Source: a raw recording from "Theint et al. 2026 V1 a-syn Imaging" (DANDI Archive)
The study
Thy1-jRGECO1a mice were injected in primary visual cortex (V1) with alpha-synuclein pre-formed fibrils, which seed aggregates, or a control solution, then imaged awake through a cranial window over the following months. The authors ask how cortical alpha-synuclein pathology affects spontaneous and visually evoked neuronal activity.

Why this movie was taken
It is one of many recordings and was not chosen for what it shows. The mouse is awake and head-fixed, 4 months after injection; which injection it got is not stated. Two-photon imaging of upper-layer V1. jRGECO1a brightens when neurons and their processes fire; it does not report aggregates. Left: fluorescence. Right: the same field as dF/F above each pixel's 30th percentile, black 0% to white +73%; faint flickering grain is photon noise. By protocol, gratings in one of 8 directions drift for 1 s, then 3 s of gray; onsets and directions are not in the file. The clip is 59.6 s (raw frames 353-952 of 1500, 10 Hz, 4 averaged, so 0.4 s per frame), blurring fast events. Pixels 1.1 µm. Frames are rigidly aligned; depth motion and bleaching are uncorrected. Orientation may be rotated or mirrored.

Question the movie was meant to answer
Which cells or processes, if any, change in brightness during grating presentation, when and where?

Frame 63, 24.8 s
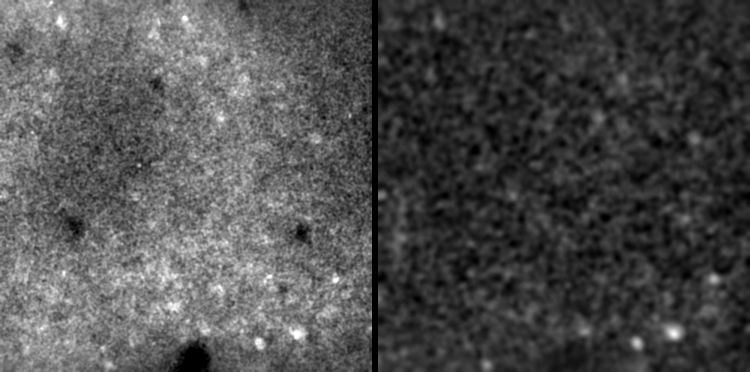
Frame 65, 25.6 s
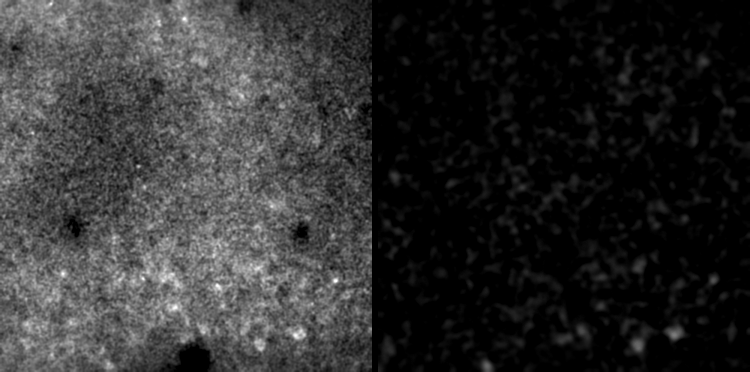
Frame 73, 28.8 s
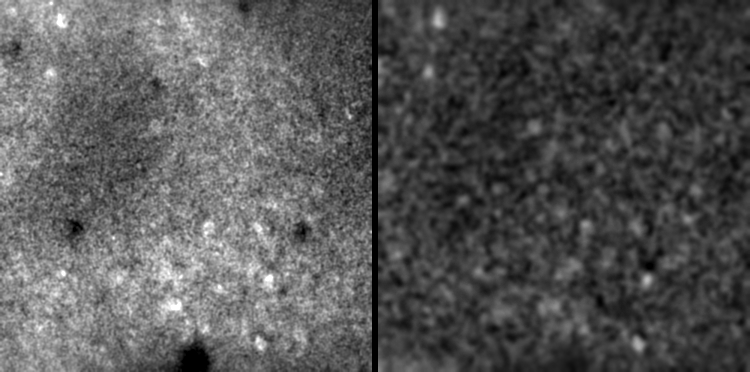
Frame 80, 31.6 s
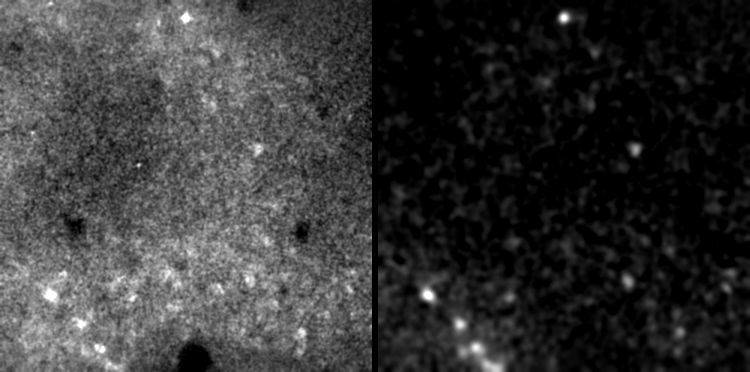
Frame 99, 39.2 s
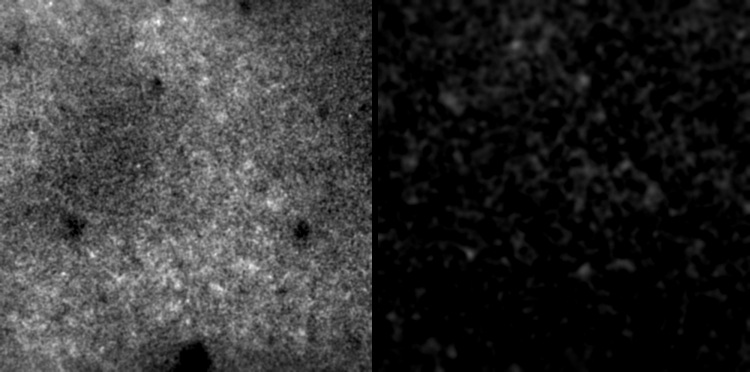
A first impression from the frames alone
A row of spots fires off-rhythm and its activity shifts toward the inner end over about 2 s. At 30.4 s the spots nearest the edge are brightest. By 31.6 s the inner profile in line with them is the strongest, and at 32.0 s it persists while the edge spots are fading. Nothing similar is seen there elsewhere in the clip. A back-propagating action potential would sweep a dendrite far too fast to be resolved here, so a shift over a second or more would need successive dendritic calcium events, branch-specific input, or several neighbouring cells recruited in turn. Its 32 s partners (about -2 s and 62 s) lie outside this clip, so a tuned response cannot be excluded.

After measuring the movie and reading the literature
Neighbouring cells burst together, not in a wave
A patch of neighbouring spots in a mouse's visual cortex, probably cell bodies, lit up for a few seconds out of step with the main visual rhythm, but they mostly started together, and the apparent travel along a row was mainly one spot that brightened late and stayed bright.

About 30 s into this recording a patch of upper-layer visual cortex beside a large vessel lights up. The event is real: 14 spots rise by 0.44-1.05 dF/F against noise of 0.05-0.12, visible in raw fluorescence as well. The patch does not shift, and the contrast of stable points stays in its usual range. It begins about 1.2 s after the phase of the dominant 4-s rhythm's peak, so 'off-rhythm' holds, although stimulus times are missing.

The claimed inward shift does not hold. Order does not follow position along the row (onset rho -0.19, peak 0.06, centre of mass 0.24), and the kymograph shows stationary spots. Nine of 14 spots reach half-height within 0.35 s; five do not. What looks like travel is mainly one inner spot of 14 that starts 1-2 s late and stays bright while others fade. One dendrite is unlikely, because the spots are active separately at other times. They are probably cell bodies, which are resolved as rings in this tissue at 6 months, but not in this movie.

Nor is the event unique. A group event at about 14 s involves as many spots (9 each, when spots are chosen without the 30-s event), though with less active area (6% against 22%). Both exceed a null that keeps stimulus phase (p 0.001). When both events are left out of the choice of spots, few spots remain in the patch and the excess disappears (5 of 9, p 0.52). The co-activity therefore rests on spots that fire mainly in these events.

The same mouse two months later shows a burst in the same corner at frames 66-70, with cell bodies lighting over successive frames. I do not count this as a repeat. Its cell count is not significant with independent spots (7 of 11, p 0.19), and the image loses sharpness at its onset, so movement or arousal may contribute. The remaining four movies show nothing significant.

I conclude that this is an ordinary local burst of neighbouring cells with mostly near-synchronous start and unequal durations. Coactive V1 ensembles are well known (PMC8376248); only the instance is new. The trigger and mechanism are untested: a direction-specific response, an off-response and an arousal event all remain possible, and the averaging to 0.4 s could hide a fast front. The injection given to this mouse is unknown, and the source preprint could not be opened.

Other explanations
1. Slow travelling wave or successive events along one dendrite: about 5%. No sloping front, no positional order, separate spot histories. A front crossing within 0.4 s is untestable.
2. Sequence in time without spatial order (a refinement, not exclusive): about 25%. For: late inner spot; cell bodies light over frames 67, 68, 69 at 6 months. Against: order between the two events in this clip correlates only weakly (rho 0.42, p 0.26, n 9).
3. Movement or focus change: about 5% for this event. NOT excluded for the 6-month event: stable-point contrast falls to 0.75 at frame 67 (baseline 1-99% 0.89-1.08) and image correlation falls to 0.80 in both patch (median 0.92) and vessel (0.95).
4. Ordinary response to one grating direction or offset: cannot be excluded; the partner trials 32 s away lie outside the clip. Roughly even odds with internally generated activity or arousal.
5. Epileptiform or pathology-related burst: under 5%. Ordinary amplitudes, two events, treatment unknown, no electrical recording.

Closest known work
PMC8376248 (opened, passages), the nearest: layer 2/3 ensembles in awake mouse visual cortex, coactive above circular-shift chance in spontaneous and evoked activity, some stable up to 46 days. Same: coactive V1 neurons, same kind of shuffle test. Differs: ensembles from many events and matched cells; here one compact patch and two group events in 60 s. What is left as new: only this instance.
PMC8643497 (opened, passages): striatal fibril seeding raised whisking-associated correlations in somatosensory cortex, with no change in stationary epochs. Differs: group statistic, other area; our mouse's injection is unknown.
PMC5550430 (opened, passages): picrotoxin interictal events in mouse V1 start as local standing waves. Differs: drug-induced, widefield, far larger than visual responses.
PMC5604087 (opened, passages): epileptiform events in some GCaMP6 lines; none in the Thy1-GCaMP6s line tested. Differs: indicator, rate, extent.
PMC6181368 (listing only, not opened): Thy1-jRGECO1a mice.

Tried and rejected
Inward propagation by onset, peak, centre of mass and kymograph: rejected; also none at 6 months, 11 spots, rho -0.14, p 0.69. Repeat of cell order between the two events: not established. Co-activity with spots chosen on the whole clip favours events: main 10 of 12, 6-month 11 of 16. Repeated without event frames: main 9 of 17, p 0.001; without both events 5 of 9, p 0.52; 6-month 7 of 11, p 0.19; the four other movies p 0.45-0.95. Vessel: dark area smaller at some event frames (590-760 against median 754, SD 65), mostly within 2 SD, lowest 2.5 SD; not interpreted. PROCESSING: 4-frame averaging blurs events under 0.4 s and could hide a fast front or make onsets look synchronous; per-pixel dF/F and smoothing can enlarge spots in dim tissue near the vessel, but the spots are plain in the left fluorescence panel; excerpting hides the partner trials and makes rarity unmeasurable. None could create the discrete brightening itself. A check failed on a library argument and was replaced.

